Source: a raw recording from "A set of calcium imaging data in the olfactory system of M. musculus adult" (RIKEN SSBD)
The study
Two-photon GCaMP imaging in living adult mice, at several stages of the olfactory system, compares activity during nasal airflow and during odors at several dilutions.

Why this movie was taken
It is one recording of a concentration series with octylamine and 'Pna' (probably phenethylamine). This is the blank trial: no odor, inferred from the file name. The mouse is tracheotomized, with artificial sniffing, one cycle per 0.6 s (inferred). GCaMP3 (brighter when calcium rises) is in mitral/tufted cells; that these are dendrites in glomeruli is inferred. Both panels show the same 509 x 24 µm strip, 0.66 µm per pixel (enlarged 3x). Top: fluorescence in gray, fixed contrast, lightly smoothed. Bottom: dF/F against the mean of 48-53 s, 4 µm blur: black no change, red +30%, yellow +80%, white +150% or more, blue -25%, cyan -50%. 207 frames, 0.106 s apart, each the mean of 3 scans, cover 48.0-69.8 s of a 73 s recording. Stimulus times are not recorded; odor trials in this series start at about 55 s (inferred). No sniff trace, and no motion, bleaching or detector-offset correction, so shifts in position or focus can look like signal.

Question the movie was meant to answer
Without odor, does mitral/tufted cell fluorescence change over time or with the sniff cycle, and if so where in the strip?

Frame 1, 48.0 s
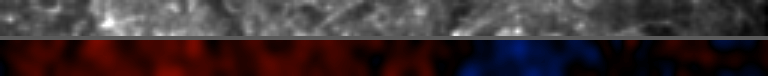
Mitral and tufted cells, the output neurons of the olfactory bulb, each send an apical dendrite into a glomerulus, where it receives glutamate from sensory axons that share one odorant receptor. Local interneurons inhibit both the axon terminals and the dendrites. Depolarization and spikes let calcium into the dendrites, and GCaMP3 brightens. From other work, many sensory neurons also respond to the pressure of airflow, so clean air alone can drive glomeruli at the sniff rhythm, with phases that differ between them. This blank trial tests how much activity the artificial sniff, about six frames per cycle, produces without odor.

The dendrites already carry resting signal: the strip holds a dense, mottled neuropil with bright puncta and a few oblique processes, divided by dimmer gaps that are probably glomerular borders. Calcium is not uniform. Over more than half of the strip, including the brightest punctum, GCaMP3 sits modestly above its 48-53 s mean, while a neighbouring stretch of roughly 90 µm, about one glomerulus wide, sits below it. The dim far end is mixed and near baseline. These glomeruli may be at opposite sniff phases, but slow drift or a focus shift could give the same pattern; one frame cannot tell.

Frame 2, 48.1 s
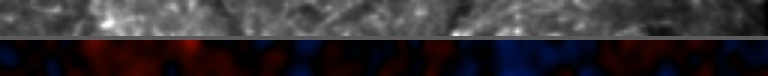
GCaMP3 falls back toward its mean across much of the strip within a single frame. The near end drops by about 10 percentage points and the middle stretch with oblique processes by about 8; both reach their mean and break into weak patches. The neuropil around the brightest punctum loses about 6, so it joins the drop, but from a higher start, and still sits about 7% above its mean. Only the low stretch beyond the middle does not fall, so its dendrites do not simply follow the others.

If calcium is behind the drop, dendrites could be coming off a sniff-driven peak as glutamate input wanes and calcium is pumped out. A decay constant of about 150 ms is quoted for GCaMP3 from high calcium [PMC4429559], so a fall of this size in 0.1 s is quick but possible. A small focus shift from brain pulsation remains an alternative, although the processes keep their lateral positions while they dim. A repeat about every six frames would favour the sniff, unless brain motion shares that rhythm.

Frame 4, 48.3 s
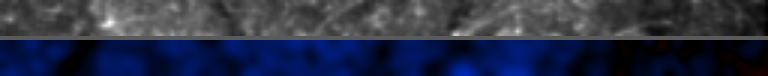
Mitral and tufted dendrites are now dimmer than their 48-53 s mean along most of the strip, probably near a trough between sniff-driven inputs if calcium is the cause. GCaMP3 fell by about 9-11 percentage points in the first 0.1 s and by a further 2-6 in the next, to roughly 10-14% below the mean. The neuropil around the brightest punctum trails the middle slightly, by less than one frame. The stretch beyond the middle was already low but also drops, from about 5% to 12% below, so its dendrites share this fall. The dim far end dips only about 3%, perhaps because it holds few labelled dendrites.

A fall spanning several probable glomeruli needs a shared cause: waning airflow-driven glutamate input with calcium clearance, or a change in focus. The processes hold their lateral positions without paired gains and losses at their edges, so sideways motion is unlikely; axial motion remains possible. The opposite-phase idea weakens, since the neighbouring stretches are now low together; different timing remains possible.

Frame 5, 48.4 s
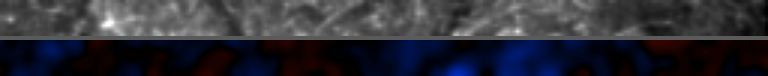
Calcium in most mitral and tufted dendrites probably begins to rise again, as a new airflow-driven glutamate input would cause. GCaMP3 returns from roughly 11-14% below its mean to near it around the brightest punctum and through the middle stretch. Recovery is uneven: the near end is still about 6% low and the stretch beyond the middle about 8% low, as it was at 48.0 s when its neighbours were high. Different glomerular timing is therefore still possible, but so is a slow baseline offset there.

The rise of about 11 percentage points in 0.1 s is as steep as the earlier fall, so speed alone does not separate calcium from motion. A recovery about 0.4 s after the first high frame could fit one 0.6 s sniff cycle, though one swing shows no rhythm. Puncta and oblique processes brighten in place and in proportion to the neuropil around them; this suits a change in calcium, although a small return of focus cannot be excluded.

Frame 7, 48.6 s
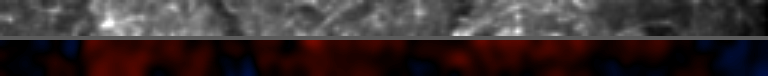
Mitral and tufted dendrites are probably at a new calcium peak, as a fresh airflow-driven input would produce. GCaMP3 now sits roughly 5-9% above its mean in three stretches: around the brightest punctum, through the middle, and beyond the middle. The first two rose within one frame; the neuropil around the brightest punctum then held, while the middle already began to fade. The stretch beyond the middle started lower, only reached its mean in that frame, and went above it in the next, so its dendrites peak later, perhaps by 0.1 s. The near end only regains its mean, so its swing is weaker this time.

This high comes about 0.6 s after the one at 48.0 s, one sniff cycle, but a single repeat does not establish a rhythm. The stretch beyond the middle was low then and is high now, so the steady low baseline I suggested there is unlikely, and so is strict opposite phase. Its signal may vary between cycles. Sniff-linked focus change remains possible, though by itself it would not readily explain the staggered rise.

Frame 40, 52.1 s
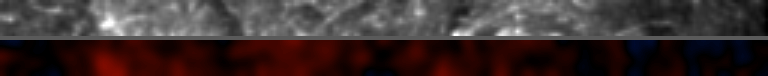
Mitral and tufted dendrites in most of the strip cycle around a roughly stable level, as repeated clean-air input would produce. GCaMP3 is again about 10% above its mean around the brightest punctum and through the middle and 5% beyond it, about six sniff cycles after 48.6 s. Between them the peaks vary: the near end reached about 13-16% at 49.2, 50.4 and 51.0 s, and the stretch beyond the middle about 13-14% at 50.4 and 51.0 s, before both weakened again.

In the last cycle the middle was high at 51.5 s and the neuropil around the brightest punctum caught up one frame later; both were lowest at 51.9 s and recovered by 52.1 s. Averaged over the cycles so far, this lead is only about 0.03 s, and the stretch beyond the middle, despite its late rise here, lags little. The outermost dim far end does cycle, by about 6-7% either side, and peaks about 0.13 s before its bright neighbours. Glomeruli receiving airflow input at different sniff phases would fit. Rises and falls are about equally fast; with decay near 150 ms, GCaMP3 could follow them, so a focus change is not required.

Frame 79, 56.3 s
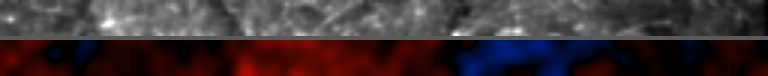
Mitral and tufted dendrites break from their steady cycle near 55 s, in different directions in different stretches. At the near end one cycle drops out: GCaMP3 stays about 14-17% below its mean from 54.3 to 54.9 s, while the middle and the neuropil around the brightest punctum still peak weakly. Within the next 0.2 s the near end jumps to 18% above its mean and the outermost far end to 20%; peaks of 17-21% follow around the brightest punctum and in the middle. The stretch beyond the middle instead stays about 2-15% low from 55.0 s on, apart from one punctum.

Each change ends near a border between stretches, nearly all of a stretch moves in one direction, and the tissue does not slide sideways. Altered airflow input and local inhibition therefore fit better than displacement, though focus is not excluded. In odor trials on this strip the first responses start at about 55.1-56.0 s, so switching of the air stream, or a trace of odor in it, may be the trigger; nothing here records it. The middle still rises about one frame before its bright neighbour. The narrow raised band at their border brightens without a paired loss, so it may be a separate process.

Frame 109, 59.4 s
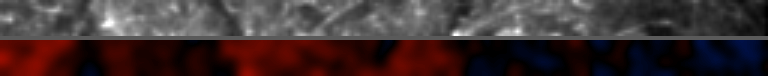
Mitral and tufted dendrites at the near end now carry a higher signal throughout the sniff cycle. GCaMP3 there peaked about 32% above its mean at 57.6 and 58.2 s, twice its size before 54 s, peaks at about 20% now, and has not fallen below its mean since 57.2 s. The stretch brightens almost as a whole, most along one bright process, and the rise stops where the neuropil around the brightest punctum begins. That neuropil keeps its usual swing. Stronger airflow input, a trace of odor, or weaker inhibition could raise calcium in one glomerulus like this; a focus shift would be expected to dim some structures while brightening others.

The middle also peaked high, about 24% at 57.0 s, and then eased. The stretch beyond the middle has partly recovered, reaching or just passing its mean at some high phases, so "settled lower" was too strong. The middle still rises first, but at this peak it crosses its mean on the way down after the neuropil around the brightest punctum. Its slightly higher baseline is enough to explain that. The cycle persists; slow changes that differ between stretches add to it.

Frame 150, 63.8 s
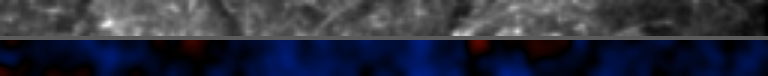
Mitral and tufted dendrites end their raised spell at the near end while the sniff rhythm goes on. GCaMP3 there last peaked high, about 22%, at 61.1 s, then dropped, and now peaks at 10% or less and falls below its mean at the low phase. The outermost far end gave a single transient of about 19% at 61.0 s, like its jump near 55.0 s. The near end was thus raised for about six seconds, with transients at the far end marking both edges. In odor trials on this strip the same far-end dendrites answer at about 60.9-62.0 s, as odor probably stops. A small response to switched air or trace odor is therefore likely here, though no stimulus trace confirms it; focus drift would not readily produce two matched edges.

The stretch beyond the middle has recovered and peaks about 9-12% above its mean, while the middle now barely exceeds its own. Delayed timing beyond the middle gains support: on two successive falls its neuropil stays raised after the others have dropped. The middle recovers and fades slightly earlier than the neuropil around the brightest punctum, so its late fall at 59.4 s probably reflected a raised baseline.

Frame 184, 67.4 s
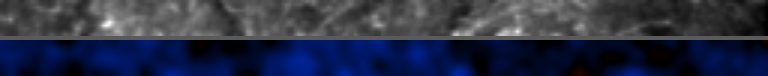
Mitral and tufted dendrites keep following the probable sniff rhythm, but at the near end the cycle now rides clearly lower. GCaMP3 peaks there ranged from about 10% below the mean at 65.9 s to 2% above it at 66.5 s, and troughs reached 18% below. The neuropil around the brightest punctum and the middle peaked at about 4-7% and fell to 15-20% below. The stretch beyond the middle hardly shifted and peaked at 11% at 66.6 s. Uniform bleaching would not spare one stretch, so weaker input, stronger inhibition after the earlier raised spell, or uneven focus drift must contribute.

The middle both rises and falls about one frame before the neuropil around the brightest punctum, so a baseline offset alone does not explain the difference. Beyond the middle, dendrites stay raised on one fall after the others have dropped, but only patchily on the next, so their late activity varies between cycles. The middle lies between these two later stretches, which a simple one-way sweep of tissue motion would not produce. Glomeruli receiving airflow input at different sniff phases would fit. The narrow border band is raised again, still without a paired loss beside it that sideways movement would give.

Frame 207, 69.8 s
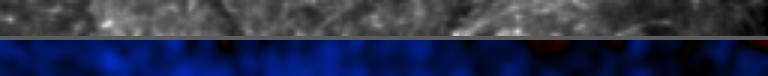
Mitral and tufted dendrites still cycle with the probable sniff rhythm at the end of this blank trial. GCaMP3 fell and recovered within about 0.6 s and is again about 15% below its mean across the near end, the neuropil around the brightest punctum and the middle. The trough before, at 69.3 s, was the deepest yet around that punctum, about 24% below, and its last peaks only reached the mean, while part of the middle exceeded its own by about 10%. The lower ride noted at 67.4 s therefore persists there but not beyond the middle, so uniform bleaching cannot be the whole cause; weaker input or uneven focus drift could add to it.

Dendrites beyond the middle again stay above their mean as the others fall, and dip later, which supports delayed timing there. The outermost far end rose while these dendrites were low, keeping its own early phase.

In the 69.3 s trough the brightest punctum dimmed more than the surrounding neuropil, then returned. Slight focus motion could do this, as could a larger calcium swing in that one dendrite. Glomerulus-specific airflow input remains plausible, but these frames cannot isolate it.

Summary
Mitral and tufted dendrites receive glutamate from sensory axons in glomeruli, and calcium entry brightens GCaMP3. Airflow alone can drive this input, partly through mechanosensation [PMC7378796]. Here the signal cycles throughout, from 48.0 to 69.8 s, with a period of 0.60 s, the expected artificial sniff. The swing is about 11-13% either side of the mean around the brightest punctum and in the middle, 8% at the near end, 6-7% at the outermost far end and 5% beyond the middle.

Slow changes were added. At the near end a cycle dropped out at 54.3-54.9 s; the signal then jumped and stayed raised until about 61.3 s, with peaks up to 32% at 57.6-58.2 s. Meanwhile the middle peaked high at 55-57 s, and the stretch beyond it was low, then recovered. The outermost far end gave brief transients of about 20% at 55.0 and 61.0 s. Later the near end, the middle and the neuropil around the brightest punctum rode 8-10% low, but the stretch beyond the middle only about 2%, so uniform bleaching is not the whole cause.

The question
Yes, fluorescence changes both over time and with the sniff cycle. The cycle appears in every stretch, most weakly in the inner part of the dim far end. A small slow response also appears between about 55 and 61 s, clearest at the near end; it is far weaker than the near-end peaks of about 110-280% in the odor trials checked.

Calcium is the likelier main cause of the rhythm. Nearly all parts of a bright stretch rise and fall together, the tissue moves sideways by less than about 0.2 µm, and GCaMP3, with a quoted decay near 150 ms [PMC4429559], can follow it. In four odor trials on this strip, the near end's cycle shrank to about 0.4-2% after the odor response although its brightness had nearly returned, while the neuropil around the brightest punctum still cycled by about 10%; shared focus motion would not do that. Without a sniff trace or a calcium-insensitive label, some focus contribution remains possible.

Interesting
1. Stretches peak at different sniff phases. Averaged over the movie, the middle leads the neuropil around the brightest punctum by about 0.03-0.04 s, the stretch beyond it lags by about 0.02 s, and the outermost far end leads by about 0.13 s. The four odor trials show the same order before odor, though the middle's lead is smaller there, so glomerular identity probably sets the phase. Fairly sure of the order, less of the cause. Record nasal pressure, vary sniff rate, and image a calcium-insensitive red label.

2. The changes at 55.0 and 61.0 s match the times when the odor trials begin to respond and when their far end gives a late, probably odor-off, transient. Switching may alter airflow, or the delivery line may carry trace odor. Moderately likely, but from one trial without a stimulus trace. Repeat blanks with valve time, nasal pressure and an odor sensor recorded, with clean and used lines.

3. During that period the near end rose while the stretch beyond the middle fell, each change ending near its borders. Lateral inhibition between glomeruli could do this, or separate changes in sensory input. Low confidence. Image sensory axon terminals in the same glomeruli, then block local inhibition.

